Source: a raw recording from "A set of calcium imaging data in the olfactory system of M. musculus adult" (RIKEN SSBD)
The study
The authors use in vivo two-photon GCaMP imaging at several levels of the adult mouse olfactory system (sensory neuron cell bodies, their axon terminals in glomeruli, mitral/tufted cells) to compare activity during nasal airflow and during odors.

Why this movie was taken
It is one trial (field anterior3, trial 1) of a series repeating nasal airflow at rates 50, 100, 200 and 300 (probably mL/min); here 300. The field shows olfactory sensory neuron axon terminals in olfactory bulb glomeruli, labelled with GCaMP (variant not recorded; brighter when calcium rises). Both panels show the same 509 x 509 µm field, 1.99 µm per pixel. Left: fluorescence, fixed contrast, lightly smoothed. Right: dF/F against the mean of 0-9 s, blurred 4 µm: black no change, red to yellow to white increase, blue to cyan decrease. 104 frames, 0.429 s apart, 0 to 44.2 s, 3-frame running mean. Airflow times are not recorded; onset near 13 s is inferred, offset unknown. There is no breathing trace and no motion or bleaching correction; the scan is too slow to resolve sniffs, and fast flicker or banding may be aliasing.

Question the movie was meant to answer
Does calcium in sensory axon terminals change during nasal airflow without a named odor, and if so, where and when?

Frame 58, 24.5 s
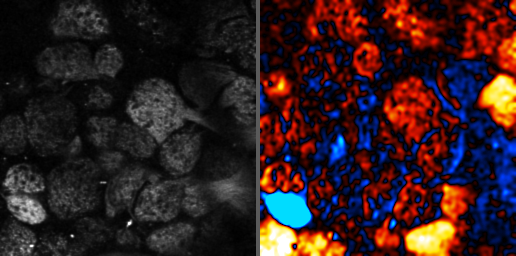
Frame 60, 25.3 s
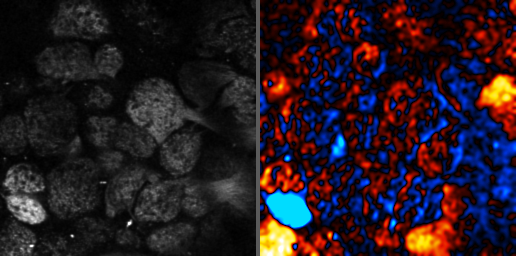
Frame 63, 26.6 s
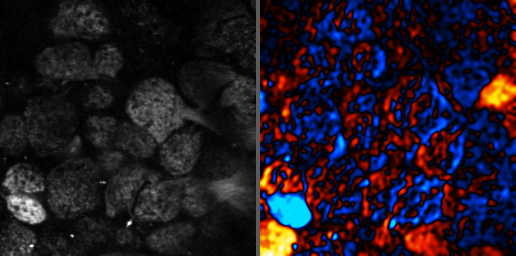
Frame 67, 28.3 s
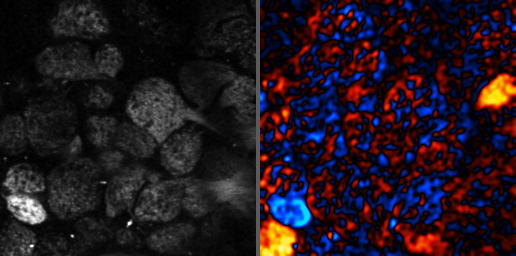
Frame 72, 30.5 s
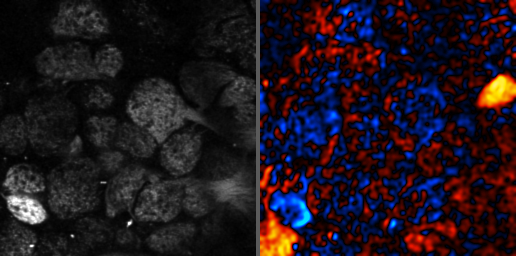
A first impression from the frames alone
One receptor type stays active about twenty seconds after the shared offset and regains calcium on the way. Seen: at 24.5-25.3 s the lower part of the patch clears with the other responders, while the upper part keeps a sharp-edged gain. It brightens again between about 27.5 and 30.5 s, drops around 36-37 s and is still clearly raised at 44.2 s. Known: clearance and GCaMP unbinding can only lower the signal. Inference: firing is renewed or persistent, from odor retained in mucus, slow transduction shut-off or breathing-driven input. The notes say it recurs in repeats, which argues against a chance focus change. Whether it fully returns to baseline is not shown, so a lasting change in depth at the field edge is still possible.

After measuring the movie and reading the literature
One glomerulus keeps glowing after the airflow stops
After air puffed into a mouse's nose stops, one cluster of smell-nerve endings, of 43 responding regions measured in a single field, stays clearly brighter for about twenty seconds in all six trials examined; its apparent re-brightening on the way is not reliable, and the cause is untested.

When airflow ends at about 24 s most of this field goes quiet: the lower region of the right-edge patch and the central glomerulus reach half of their stimulus level by 24.5 s. The upper region does not follow. It is still +31% at 44 s in this movie, and 6.0 to 13.5 baseline SD above zero at the end of all six movies opened. Segmenting the field from other trials gives 43 responding regions, some of them parts of one glomerulus; this is the only one above +10% after 40 s in all six. It is not simply the extreme of two classes: the bottom-left region clears with a time constant of 5-7 s, and two others linger briefly.

An imaging artefact is unlikely. The tail survives registration, brightens 99-100% of the region's pixels without changing its texture, involves no clipping, and baseline brightness is not raised in later trials. All movies are of one field and probably one animal.

The second claim, that calcium is regained at 27-30 s, came out against. The raw rise is +9.8% here, but surrounding tissue recovers from a dip over the same seconds. Over six movies the rise averages +5.7% raw, +1.3% (SEM 2.0) against the central glomerulus and -5.5% against pale tissue. Only this movie keeps a rise above its pre-airflow swing after central correction. Aliased breathing could also produce it.

The cause is untested: there is no breathing trace, scrubbed air or odor measurement. Persistent sensory drive is preferred because the same region sheds 44-55% of its signal within about 3 s in five of six movies, so indicator kinetics alone are a poor explanation; at rate 100, however, only 3% is lost. The tail is 51-65% at rate 300, 47% at 200 and 33% at 100, a weaker dependence than the in-flow response, with one movie at each lower rate. A slow component is already present during flow with four different references, but whether it keeps rising after flow depends on the reference. An odorant retained in mucus fits best (about 0.5); slow transduction shut-off is the main rival (0.25).

The source paper is not supplied; its Figure 1D could not be seen. The nearest opened paper, PMC6597857, attributes brief post-odor transients to incomplete clearance from the nose; PMC8092659 describes prolonged responses without NCKX4. What is left is a reproducible long tail in one region after airflow with no named odor: a modest new case of a known kind, and a hint that such trials may contain odor.

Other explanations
(a) Slow transduction shut-off or prolonged firing intrinsic to that OSN type, about 0.25. For: loss of NCKX4 prolongs OSN responses past odor end (PMC8092659). Against: nothing decisive; the partial step fall could be the mechanical part ending.
(b) Breathing-driven or raised basal input after flow, about 0.1. For: ragged traces after offset. Against: flat before airflow. Aliasing at 2.3 Hz prevents the test.
(c) Slow calcium clearance or indicator kinetics alone, about 0.1. For: only 3% lost at offset at rate 100. Against: 44-55% lost within about 3 s in the other five; most regions clear fast. A separate slowly clearing subset of axons is not excluded.
(d) Focus, motion or lasting depth change, about 0.03. Against: registration, texture, uniform gain, sharp border, baseline not raised in later trials, 6 of 6 repeats.
(e) Presynaptic modulation in the bulb, about 0.02; untested.
REBOUND separately: recovery from a field-wide dip (blood absorption, slight z-shift or out-of-focus GCaMP) plus fluctuation, about 0.75; renewed firing about 0.25.

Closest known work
NEAREST: PMC6597857 (opened, passages). Small transients just after odor stimulation are attributed to incomplete clearance of odorant in front of or inside the nose. Same: signal after stimulus end. Differs: named odor, brief. Left as new: a tail of about 20 s in one of 43 regions after airflow with no named odor, repeated in 6 of 6 movies of one field.
PMC13116878 (opened, passages): airflow-evoked activity is glomerulus-specific, citing Iwata 2017 for responses in about half of glomeruli; no tail in the passages read.
PMC8092659 (opened, passages): NCKX4 loss greatly prolongs OSN responses; a knockout.
PMC8085013 (opened, passages): Olfr73 cilia stay active after a 1 s eugenol pulse; ex vivo.
PMC6385289 (not opened, abstract): enzymes clear odorants from olfactory mucosa.
PMC6768483, PMC9352350, PMC7335155 (opened, passages): no matching tail seen. PMC4585128: word search found no match.

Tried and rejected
Lateral motion, clipping, bleaching and lasting depth change rejected as causes of the tail. Rebound tested against three references and rejected as a general feature. Pale tissue may lose its own out-of-focus signal, so dividing by it may overcorrect; the central glomerulus is the fairer reference. 'Slow component peaks after offset' tested with four references and dropped. Exponential fits to a weak bottom-middle responder gave meaningless constants and are not used.
COULD PROCESSING MAKE IT? The 3-frame mean smears by about one frame and the light blur by a few micrometres; neither makes a 20 s tail in one region. Gamma was inverted; the detector offset is not subtracted, so percentages, though not the presence or order of effects, are uncertain. The mean and slow sampling can turn breathing into slow ripples, so the 27-31 s rise and 36-37 s drop could be aliased. The recording ends at 44.2 s, so the full length is unknown.

